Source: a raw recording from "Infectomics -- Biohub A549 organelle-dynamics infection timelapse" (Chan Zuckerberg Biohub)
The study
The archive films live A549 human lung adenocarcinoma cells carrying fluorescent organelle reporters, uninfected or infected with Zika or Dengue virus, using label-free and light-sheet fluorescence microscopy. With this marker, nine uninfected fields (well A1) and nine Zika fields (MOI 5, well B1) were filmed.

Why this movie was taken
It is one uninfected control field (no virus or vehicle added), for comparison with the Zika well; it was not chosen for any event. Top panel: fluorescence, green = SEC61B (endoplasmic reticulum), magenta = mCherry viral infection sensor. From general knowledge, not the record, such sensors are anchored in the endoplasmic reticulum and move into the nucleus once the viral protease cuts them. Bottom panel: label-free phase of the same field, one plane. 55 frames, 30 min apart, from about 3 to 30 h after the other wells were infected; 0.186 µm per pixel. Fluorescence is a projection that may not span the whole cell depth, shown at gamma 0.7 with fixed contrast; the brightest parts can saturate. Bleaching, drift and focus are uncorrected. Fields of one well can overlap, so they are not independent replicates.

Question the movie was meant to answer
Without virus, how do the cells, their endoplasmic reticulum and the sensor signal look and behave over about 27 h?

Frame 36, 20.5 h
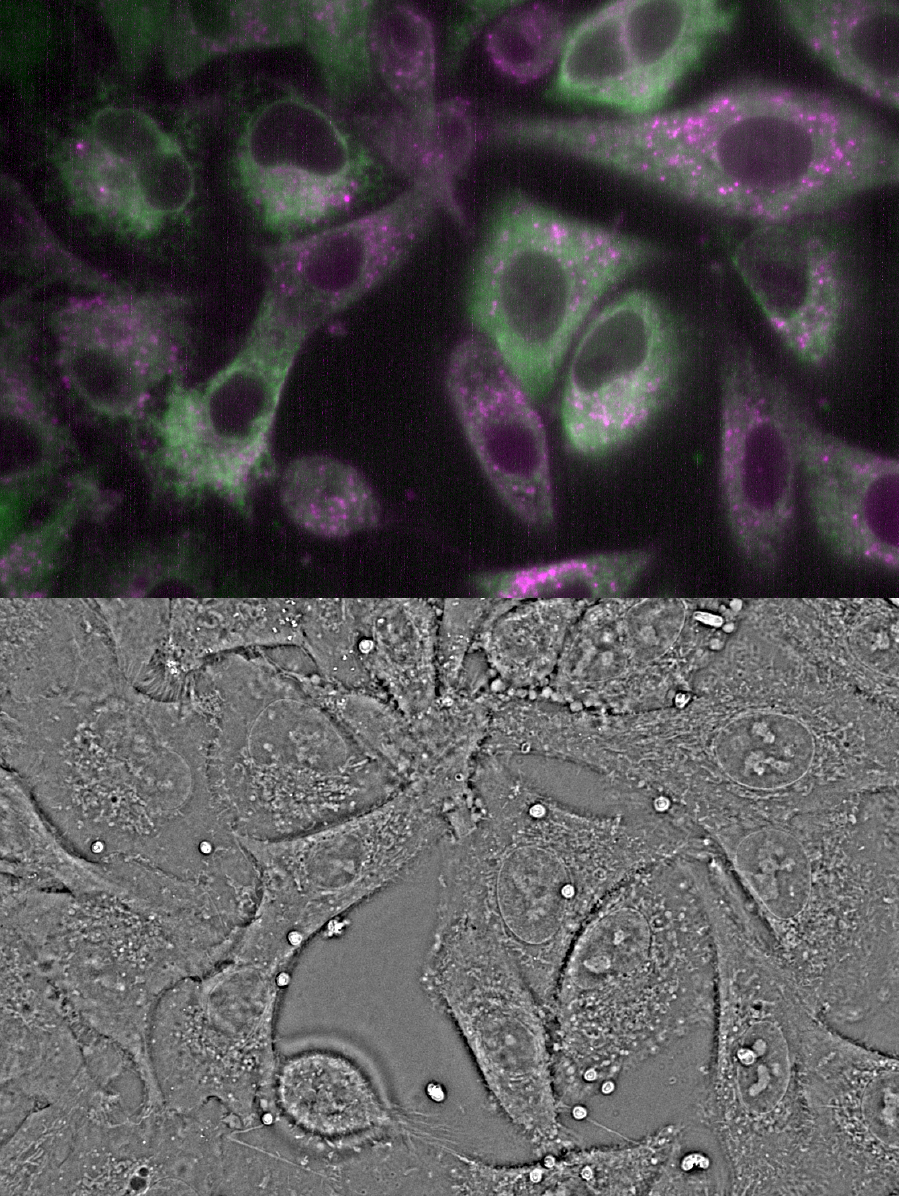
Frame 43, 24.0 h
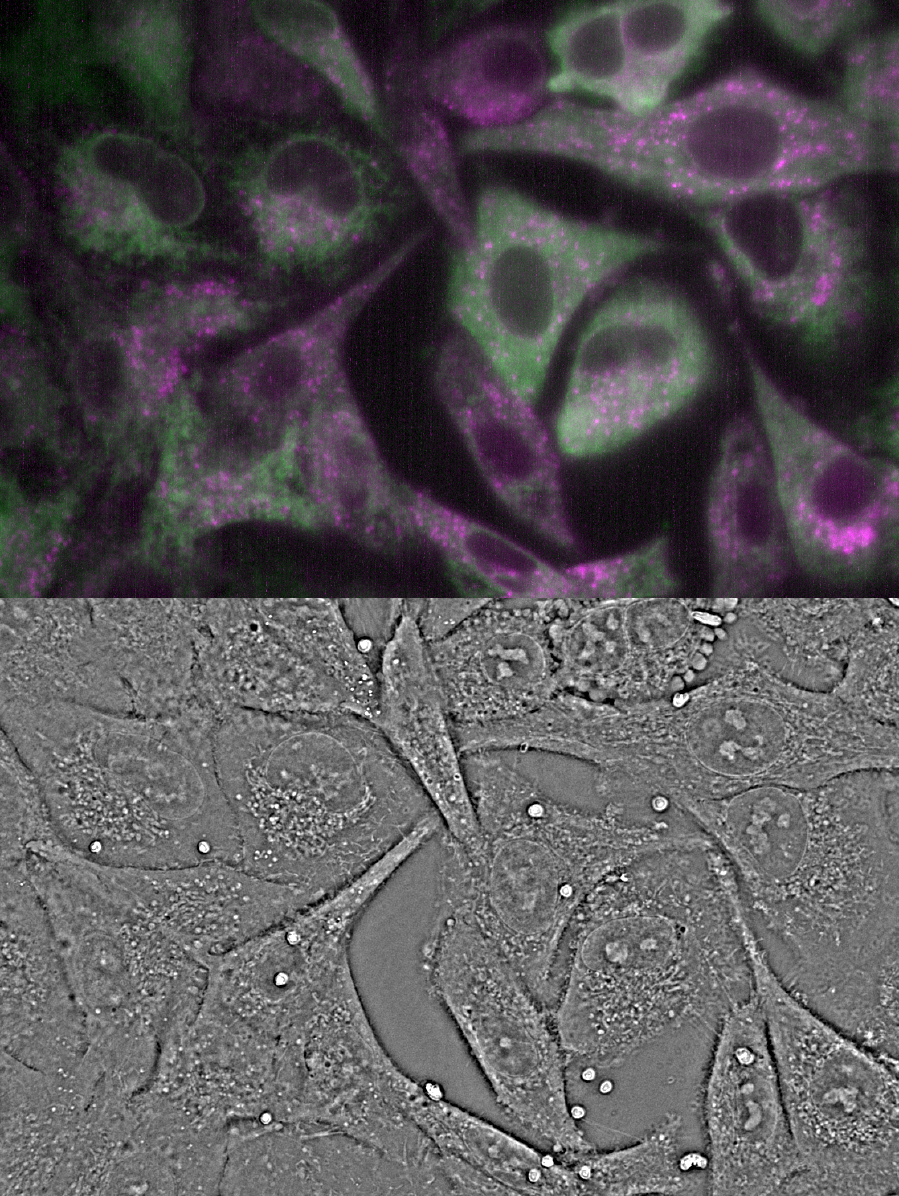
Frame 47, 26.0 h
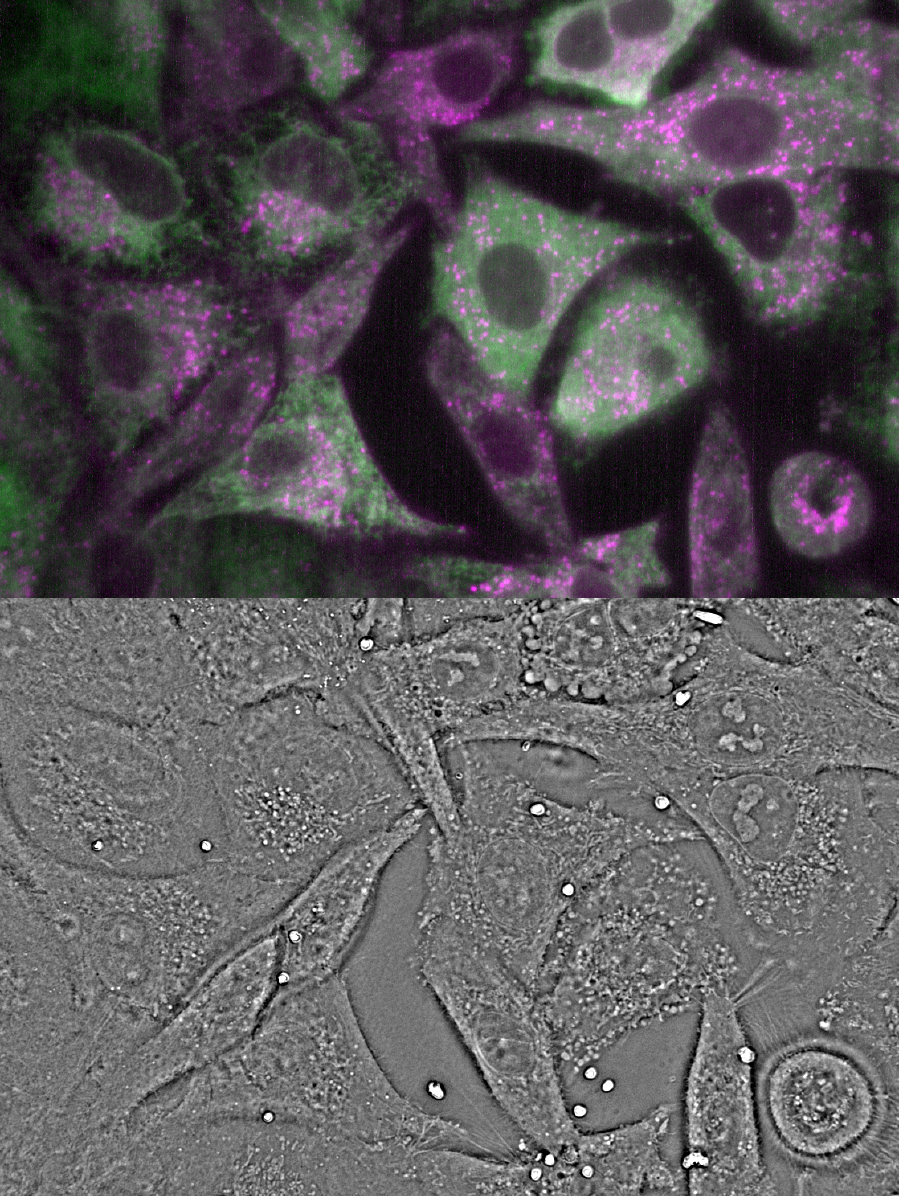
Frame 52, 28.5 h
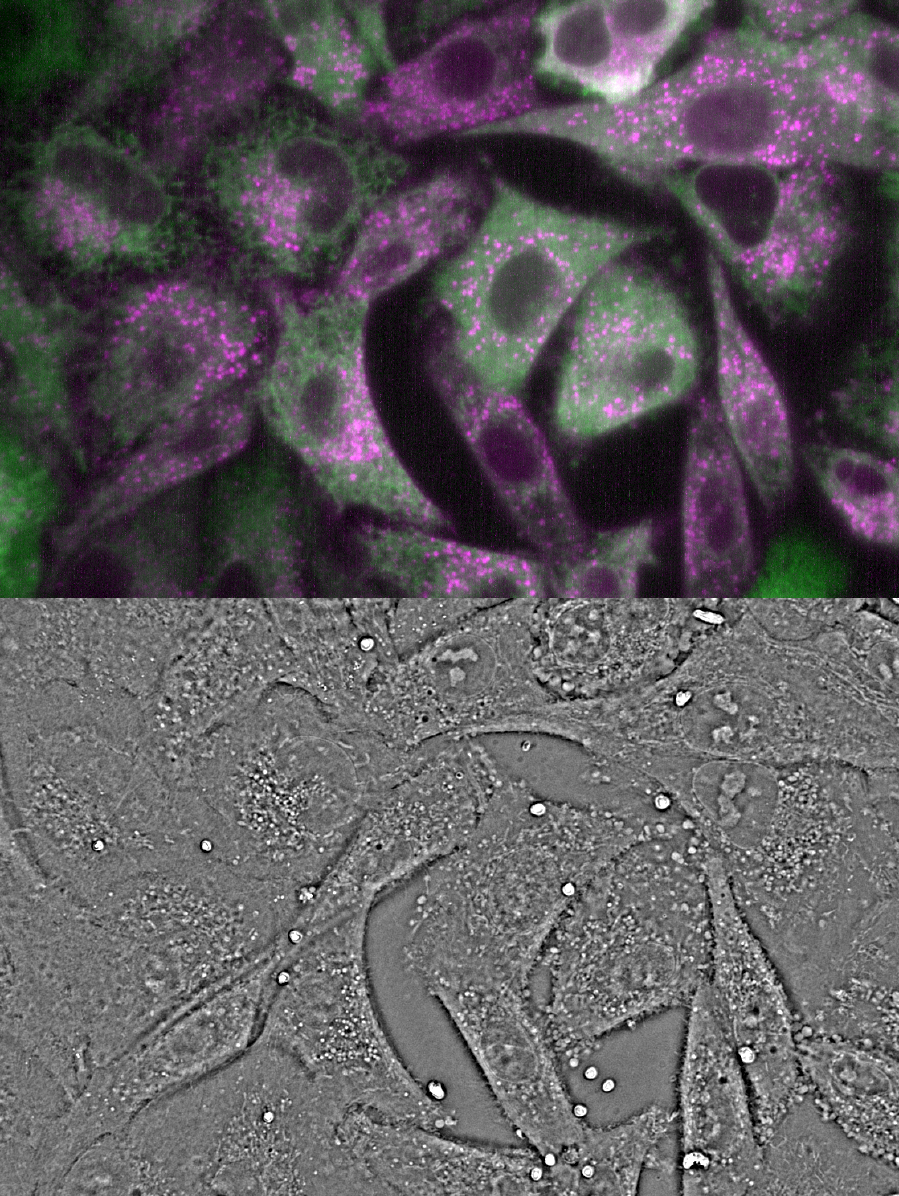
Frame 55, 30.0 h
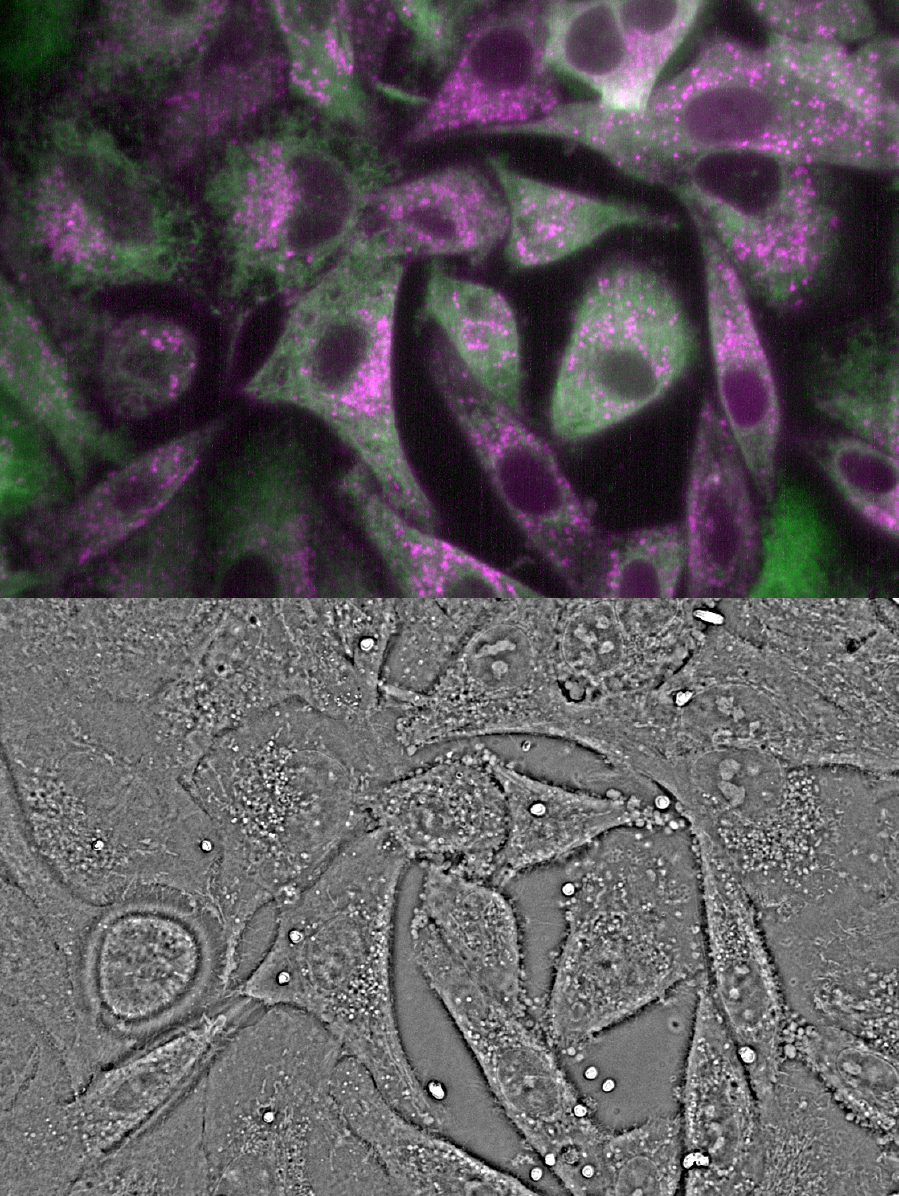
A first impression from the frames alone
Nuclear sensor haze may peak soon after mitosis and come close to an infection-like reading. Seen: the mother has a hazy nucleus, the mitotic sphere has none, and by 30.0 h the inner daughter's compact nucleus is among the haziest in the field. The flattened daughter at the upper edge also has a strongly hazy nucleus at about 23-25 h. Inference: re-import of a soluble mCherry pool into small new nuclei could transiently raise the nucleus-to-cytoplasm ratio. Uninfected post-mitotic cells would then be the likeliest false positives for a Zika classifier. Greater cell thickness or lower SEC61B signal could give the same look.

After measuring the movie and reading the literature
New daughter nuclei slightly hazier, not infection-like
In nine divisions of uninfected cells, daughter nuclei usually read slightly higher for the red infection sensor than their mother's did and stayed so for hours, without a general early peak and well short of established Zika infection, for a reason these flat projections cannot show.

What could not be tested comes first: without z-stacks or a sensor that cannot be cut, the cause of any nuclear haze here is unknown, and a projection can put cytoplasm on top of a nucleus. The brief early peak came out against. The false-positive claim was not tested with a classifier.

The sensor should stay on the endoplasmic reticulum unless a viral protease frees it. The inner daughter of the late division is hazier than its mother: nucleus-to-cytoplasm red 0.74-0.79 at f53-55 against 0.49-0.59, nuclear red about 183 against 133, with little SEC61B in the outline at f54-55. Its sister, the same age, stayed at 0.49-0.59. From f50 to f52, when a peak would be expected, the inner nucleus is covered and unreadable. The upper daughter matches its mother after SEC61B correction (0.46 each) and only looks magenta because its green is weak.

In nine divisions from three uninfected fields, daughters read higher than mothers in 14 of 15 cases at 3.5 h or later, by 0.13. Paired by division, this survives SEC61B correction (9 of 9, p=0.004) and nuclear area (8 of 9, p=0.020). My first, unpaired test had suggested that geometry explained it (p=0.23); the paired test weakens that. In the first 2.5 h the raw rise is 13 of 13 but shrinks to 8 of 13 corrected and 6 of 13 regressed, so there it is not separable from blur. Only 3 of 13 daughters had their highest clean value that early, and late minus early averages -0.015. The outer focal sister does decline in a disc measure. So: a modest, uneven, mostly sustained offset, not a general peak.

It is not infection-like. No daughter had a clean stage median above 1, and only 2 of 13 early and 1 of 15 late exceeded the uninfected 95th percentile of 0.75. Zika nuclei from 15 h had a median of 1.57, with late nuclear red about five times higher. At 10 h, 9 of 20 Zika nuclei still read at or below 0.8, so confusion is possible only with early or unresponsive cells.

Fields share one well and may overlap; sisters are not independent, so p values are descriptive. No paper comes with the record. The nearest paper opened, PMC9640912, reports no translocation in mock cells and, in the passages read, does not align to division. Nuclear resetting at mitosis is known for YAP (PMC7486942).

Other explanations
1. Projection and geometry alone: small nuclei in thick, compact cells with crowded puncta (about 40%). For: SEC61B residue rises too, f50-52 inner is covered, early rise vanishes on regression. Against: late paired rise survives SEC61B correction (9/9) and area (8/9). Area and SEC61B explain only 15% of the variance in pooled nuclei. Thickness itself untested.
2. Re-import of a soluble pool giving a transient early peak (the reader's reading; about 10% as the general rule). For: early maxima in 3 of 13 daughters, falling discs in the focal outer sister, falling nuclear red in inner. Against: 10 of 13 peak later, mean late-early -0.015, and inner's fall parallels its SEC61B. Soluble re-import without a peak is one possible cause of the best reading, untested.
3. Lower smooth cytoplasmic signal (denominator) as contributor (about 25%, overlapping the others). For: division 7 cytoplasmic red 203 to 151-166, A right 202 to 159. Against: inner 257 to 247.
4. Global late brightening (frame median red 48 to 60, f38-52): under 10%; it is a within-cell ratio and outer does not rise.
5. Infection or protease cleavage in the control: under 2%; no progressive rise, 0 of 15 daughters with a clean stage median above 1.

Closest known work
Nearest: PMC9640912 (opened in passages). FlavER, an ER-anchored NLS dengue reporter in U2OS, filmed every 20 min. Same: sensor logic, live uninfected control. It states translocation was not observed in mock cells; the Fig 7 caption gives 12 mock and 23 infected cells. Left as new: division-aligned nuclear share of such a sensor in uninfected cells, small here and of unknown cause.
PMC11203561 (opened in passages): coronavirus PLpro ER-to-nucleus sensor, N/C normalised by a second channel; no division-aligned analysis in the passages read.
PMC7486942 (opened in passages): mitosis-aligned YAP N/C in MCF10A, described as a localization-reset; a shuttling regulator, not an ER sensor.
PMC13399571 (opened in passages): unexpected free mCherry in HeLa nuclei, pore or autolysosome routes; no mitosis in the passages read.
PMC5697845 (abstract only): dengue protease sensor by nuclear translocation.

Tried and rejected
Geometry as a full explanation: unpaired p=0.23, but the paired late test is 8/9 divisions, p=0.020, so this was downgraded.
14 poor outlines were excluded; they include focal inner f51 (1.03) and all of other2 '1 left' (0.42-1.02, overlapped by a bright green cell). Adding them back: early 13/14, late 15/16 raw.
Uninfected detections at or above 0.80: eight. Two (1.77, 2.12) are a red disc in a sensor-poor green cell that also has its own dark nucleus; five have SEC61B residue of 0.52-0.60; one is 0.80 with residue 0.24. Their division history was not traced.
Automatic detections include partial outlines and some non-nuclear regions, and the second Zika movie stopped at f37 on time-out, so Zika from f42 is one field. At f55 only 5 of 11 Zika detections exceed 0.8; 19% of Zika detections from f25 are below 0.8.
One other5 division near (748,557) and the late central division in the main movie were not quantified. Checks returned nothing and were rewritten.

